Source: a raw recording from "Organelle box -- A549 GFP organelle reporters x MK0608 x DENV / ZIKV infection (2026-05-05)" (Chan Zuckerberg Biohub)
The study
Live human A549 lung adenocarcinoma cells carrying a GFP organelle marker and an mCherry virus reporter are filmed with or without dengue or Zika virus, and with MK-0608 (an inhibitor of viral genome replication) or its solvent DMSO.

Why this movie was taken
It is one field of 16 from the uninfected DMSO (vehicle) well; a companion uninfected well received 30 µM MK-0608. Fields of one well may overlap and are not independent replicates. Top left: GFP-G3BP1, a stress-granule marker (maximum projection, which may not span the whole cell depth). Top right: label-free phase, one plane. Bottom left: mCherry pAL40, a dengue infection sensor; from general knowledge, not the record, such sensors are anchored in the endoplasmic reticulum and move to the nucleus once cut by the viral protease. Bottom right: merge, GFP green, mCherry magenta. Spinning-disk confocal, 0.353 µm per pixel. Only four frames, at 0, 6, 12 and 18 h after the first, so cells can move, divide or detach unseen. Contrast is fixed, gamma 0.7; the brightest parts can saturate. No correction for bleaching, drift or focus.

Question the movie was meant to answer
Without virus or antiviral, how do the G3BP1 signal, the sensor signal and the cells look over 18 h, and does anything change?

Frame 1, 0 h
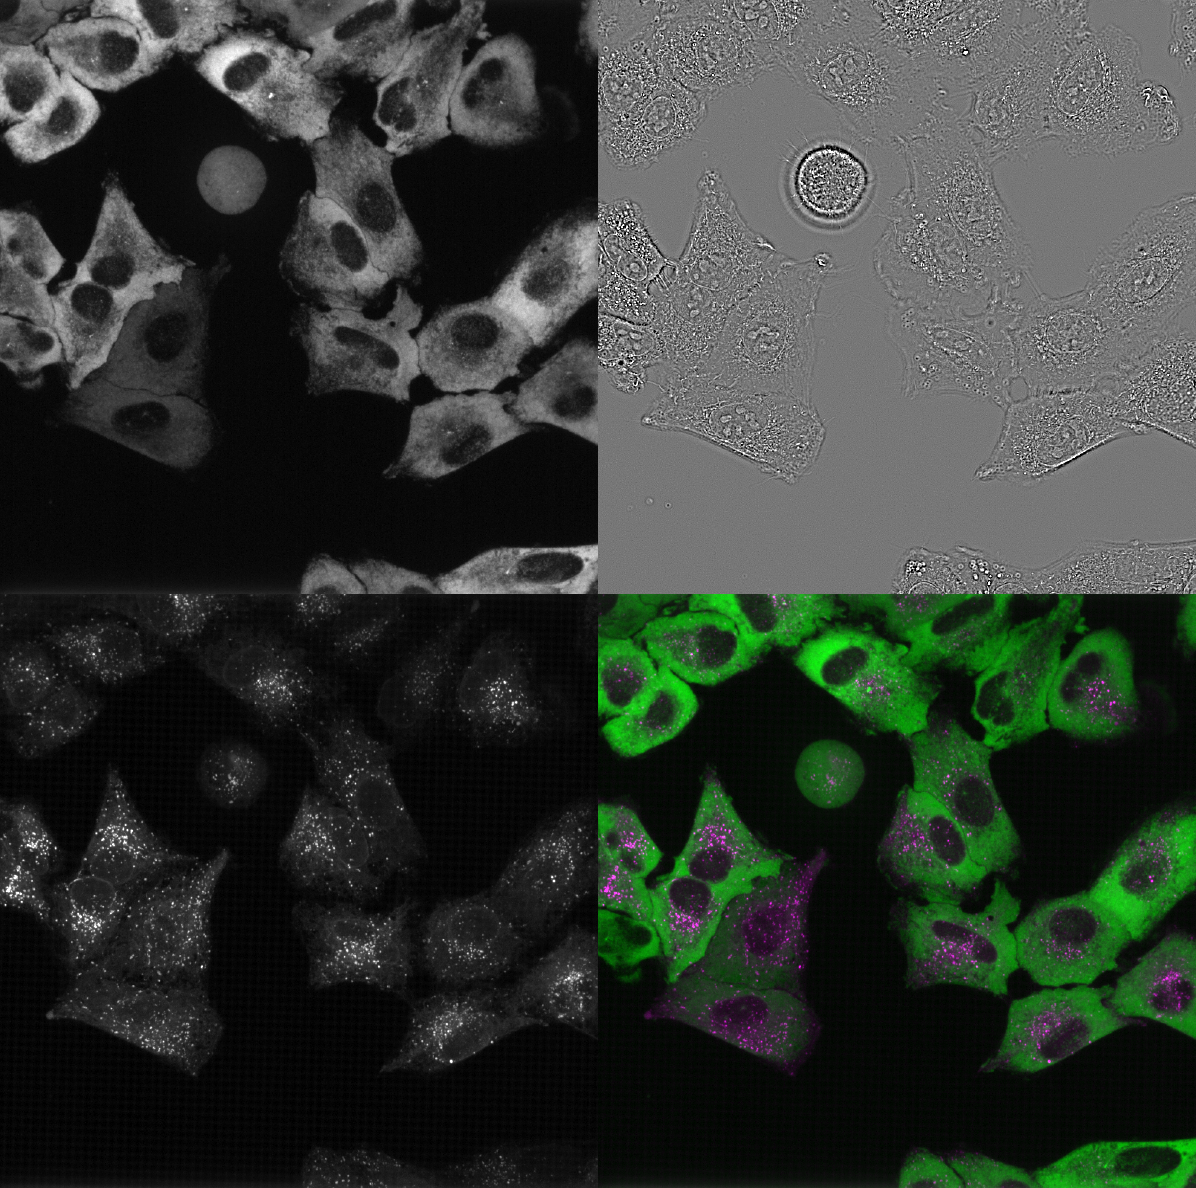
These A549 lung carcinoma cells carry two reporters that virus should disturb, and here, with only DMSO, they show the baseline. G3BP1 is an RNA-binding protein that normally stays dispersed in the cytoplasm; when stress stalls translation, it condenses with untranslated mRNA into stress granules. The pAL40 sensor is probably held at the ER until dengue protease cuts it and frees mCherry to enter the nucleus. Over 18 h the well tests whether either reporter shifts without virus.

The cells are attached, spread and apparently unstressed, in a subconfluent layer with room to move. GFP-G3BP1 fills their cytoplasm and is largely excluded from nuclei, with only sparse small specks rather than a general set of granules. Two neighbouring cells express much less of it, so brightness differs between cells before any treatment effect.

The sensor looks uncut: nuclei are not enriched in mCherry, and faint nuclear rims in some cells fit ER anchoring, since the nuclear envelope is continuous with the ER. Its bright, often juxtanuclear puncta are possibly lysosomes, where mCherry resists degradation.

One cell is round, smooth-edged and without a G3BP1-free nucleus, so it is probably in mitosis with its nuclear envelope broken down; a detaching cell is less likely but not excluded.

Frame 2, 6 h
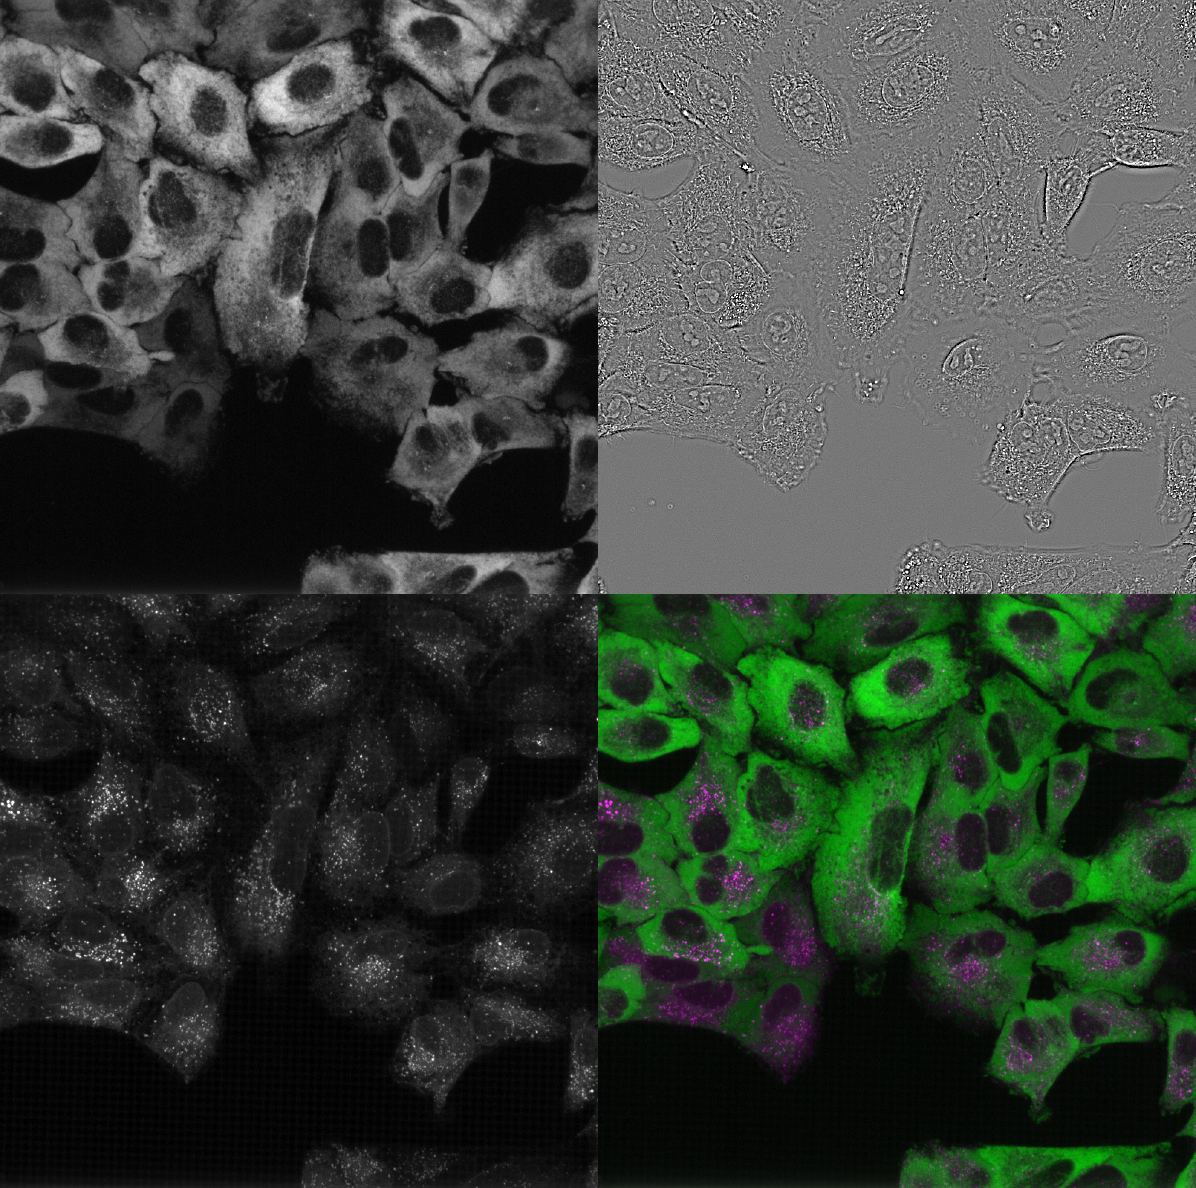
The cells have closed much of the open space by migrating, spreading and probably dividing, as a healthy, growing A549 culture does. They now cover about three quarters of the field, up from just over half, with more nuclei than before, although entry from outside also contributes. A very large, elongated cell, with a nucleus about 30 µm long, fills the space where the round cell stood. The round cell is gone: it could have divided, detached, or flattened again without dividing, even into this elongated cell, but nothing links them across six hours. Two small, narrow cells beside a remaining gap may be recent daughters, since a thin strand still joins them.

The low-G3BP1 group has grown from two obvious cells to at least four, through division, entry from outside or both.

G3BP1 remains dispersed in the cytoplasm without widespread granules, so crowding and vehicle have not triggered a general stress response. The bright line beside the elongated nucleus coincides with a sharp phase edge, so it is probably that cell's thick or folded side margin.

The sensor still forms cytoplasmic puncta and clearer nuclear rims, but bright puncta are already sparser for the area the cells cover. Faint mCherry over some nuclei probably comes from ER above or below them, with no general nuclear enrichment to suggest cleavage.

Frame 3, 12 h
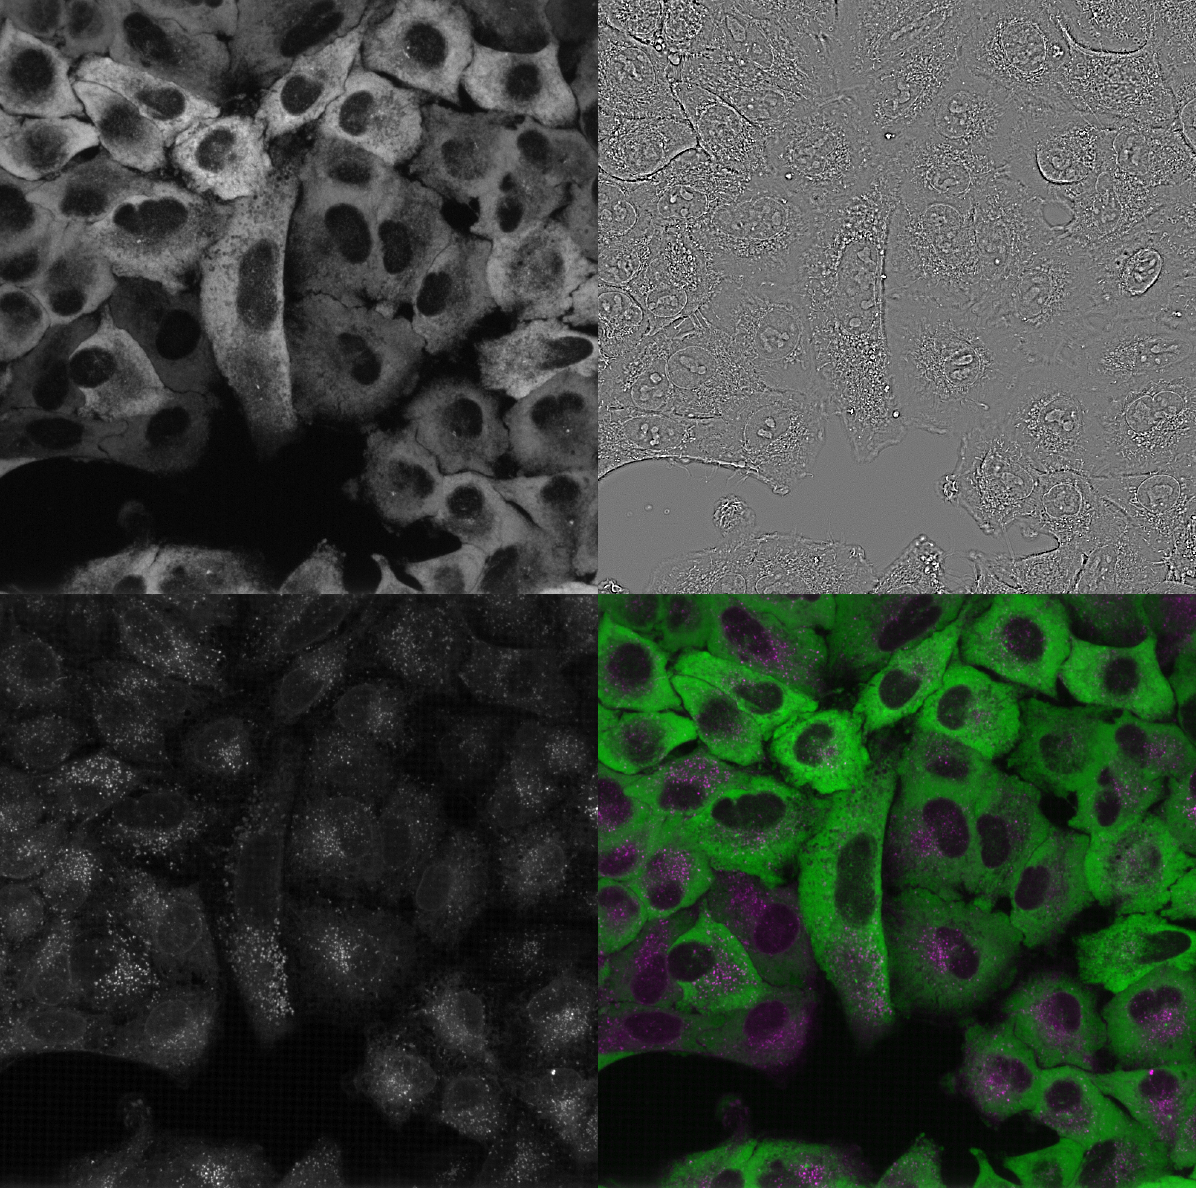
The culture keeps expanding into free space and now covers about 85% of the field. Cells on the right have nearly sealed the gap where the two narrow cells stood, leaving only small openings, and those cells have spread or moved beyond recognition. The large elongated cell has pushed a thin front roughly 20 to 30 µm into the main gap and narrowed behind it, as in directed crawling. The low-G3BP1 group's edge, in contrast, has advanced little and remains a smooth concave arc, probably held taut by contractile actin between adhesions.

G3BP1 is still dispersed, without widespread granules. The bright line beside the elongated nucleus is thinner, yet the phase edge there persists and runs further along the cell, fitting a lasting side margin rather than a stress structure.

Sensor puncta persist but continue to dim, much more than the diffuse signal around nuclei. Turnover, dilution by growth or focus could do this. Bleaching could too, if puncta hold old mCherry while new sensor refills the ER. Nuclei still show rims and no general mCherry enrichment, so cleavage is not evident. A small, granular, weakly fluorescent body in the gap appears joined by a curved, sensor-bearing stalk to the sheet below, so it is more likely a ruffling or retracting protrusion than a loose fragment. Nothing suggests widespread death.

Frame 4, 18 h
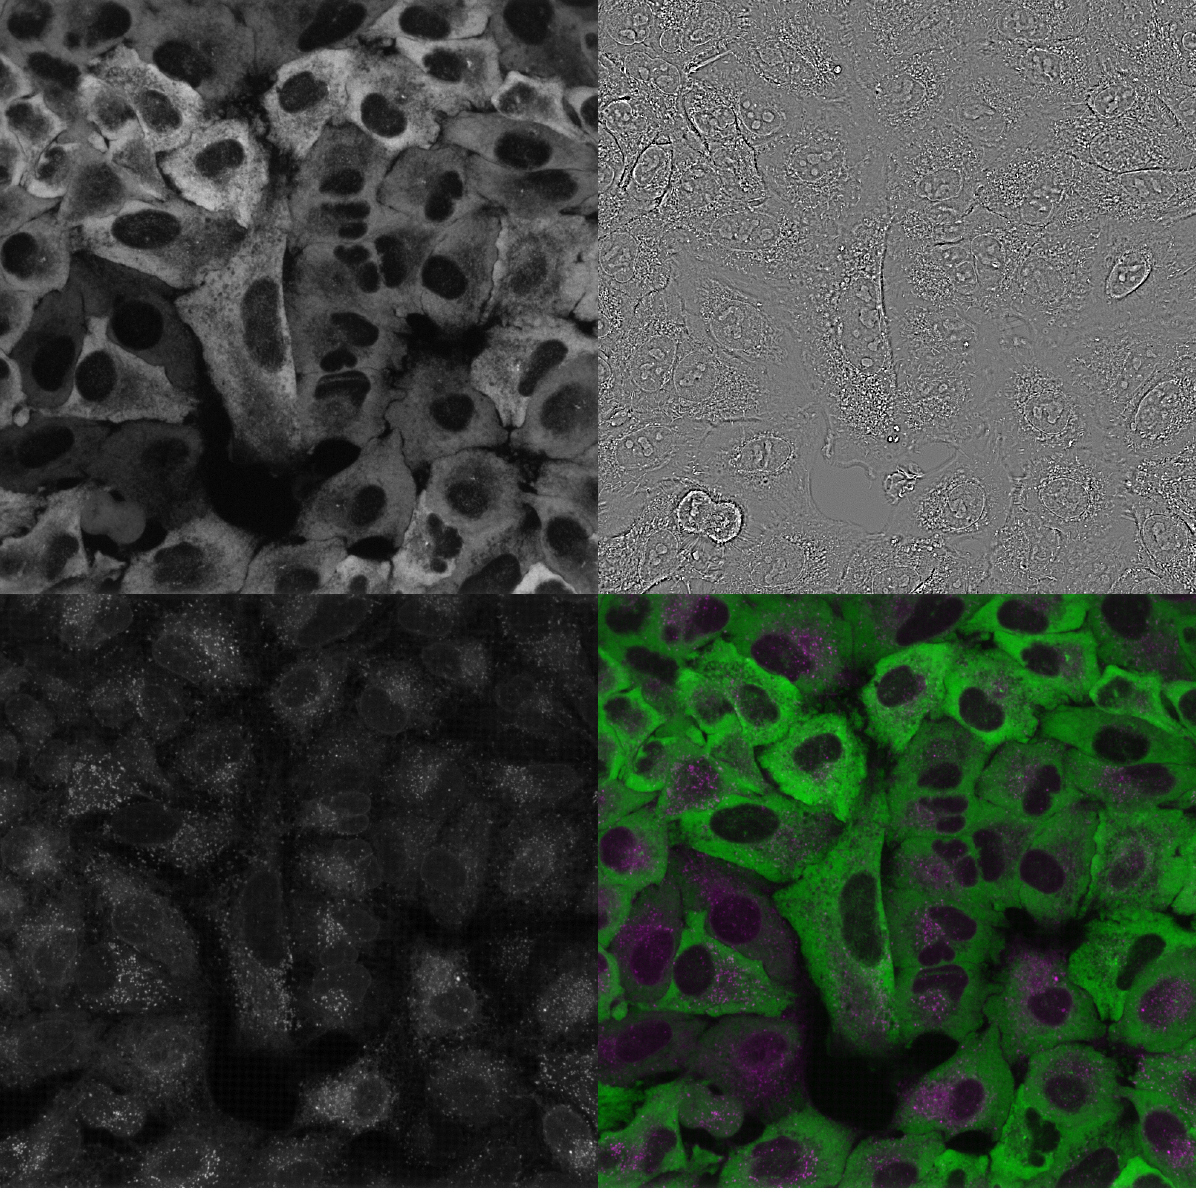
The culture has nearly become a continuous sheet, because cells have converged on the main gap from several sides while probably dividing. The low-G3BP1 cells no longer end in their smooth arc and now meet cells from below, so that edge was only temporarily held back. Only a small opening remains ahead of the elongated cell. Its front has stalled and its body has broadened, while its nucleus has moved about 14 µm toward that front.

Beside it, two cells have probably each divided: new borders separate closely stacked cells where fewer nuclei lay before. Their nuclei are split or lobed, but each piece excludes G3BP1 and many carry a sensor rim, so the envelopes have probably closed. Fresh post-mitotic nuclei may not have rounded up yet, or chromosomes missegregated, as is common in cancer lines. The lower mother already had a lobed nucleus before dividing, so some irregularity was probably inherited. A rounded two-lobed cell without G3BP1-free nuclei is probably in cytokinesis, though a dying cell is not excluded.

G3BP1 remains dispersed, and mCherry still marks puncta and rims without general nuclear enrichment, so neither reporter shows a general relocation over 18 h. The puncta are now the dimmest of the series, while the diffuse sensor signal has fallen little.

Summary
These A549 cells grow and migrate without visible general stress or sensor cleavage. G3BP1 stays dispersed in the cytoplasm unless mRNA released from polysomes triggers its condensation (PMC10824102). The sensor is thought to sit in the ER until dengue protease cuts it; a comparable ER-anchored reporter moves to the nucleus in infected but not mock cells (PMC9640912).

At 0 h, spread cells covered just over half the field, and one round cell was probably in mitosis. By 6 h they covered about three quarters, the round cell was gone and a very large elongated cell filled the space where it stood. By 12 h cells had almost sealed the right-hand gap, while the elongated cell pushed a thin front 20 to 30 µm into the main gap. By 18 h its front had stalled and only small openings remained, with about twice as many nuclei by eye as at 0 h. Division probably contributed: two stacked pairs look like daughters and a two-lobed rounded cell looks like cytokinesis. Cells also entered from outside. Throughout, G3BP1 stayed cytoplasmic with sparse specks, and mCherry marked puncta and nuclear rims, though the puncta dimmed steadily.

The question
In this field, neither reporter's location changes generally: frames at 0, 6, 12 and 18 h all show dispersed G3BP1 without widespread granules, and diffuse mCherry over nuclei typically about equal to that around them. What changes is the culture, which approaches confluence. Bright mCherry puncta fall at every step from 6 h, to about 15% of their starting density per cell area by 18 h, whereas diffuse sensor around nuclei falls by roughly a quarter at most. G3BP1 is about 20% dimmer in the typical cell area by 18 h. Bleaching, focus, dilution or turnover could explain this. Two other fields of this well and one from the uninfected MK-0608 well also fill in and lose bright puncta, though by about half, so the trend is not peculiar to this field.

The movie answers the question partly. It is one field, and brief granules or deaths could fall between frames. It cannot show that either reporter would respond to a challenge, or what MK-0608 does.

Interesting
1. Lobed nuclei are present from 0 h, and in other uninfected fields too, so they belong to this cell population rather than arising late. At 18 h they cluster, with split nuclei, in a column of probable daughters beside the elongated cell. One mother was already lobed, and closed sensor rims suggest the envelopes have reformed. Missegregation or unrounded post-mitotic nuclei remain possible. Filming every 5 minutes with a DNA dye and lamin stain would separate these.

2. The elongated cell keeps a nucleus about 30 to 33 µm long from 6 to 18 h, against roughly 20 µm for many neighbours, without visible division. It may be polyploid, perhaps after a failed mitosis, or arrested, or simply stretched by crawling; confidence is low. DNA content, EdU labelling and longer tracking would test this.

3. Low-G3BP1 cells, two at first and at least four from 6 h, stay dim as neighbours, yet carry the sensor clearly. Stable differences in transgene expression, inherited through division, are likely; division in this group is unproven. Lineage tracking, sorting and regrowth would test inheritance, and arsenite would show whether reporter level affects granule formation.

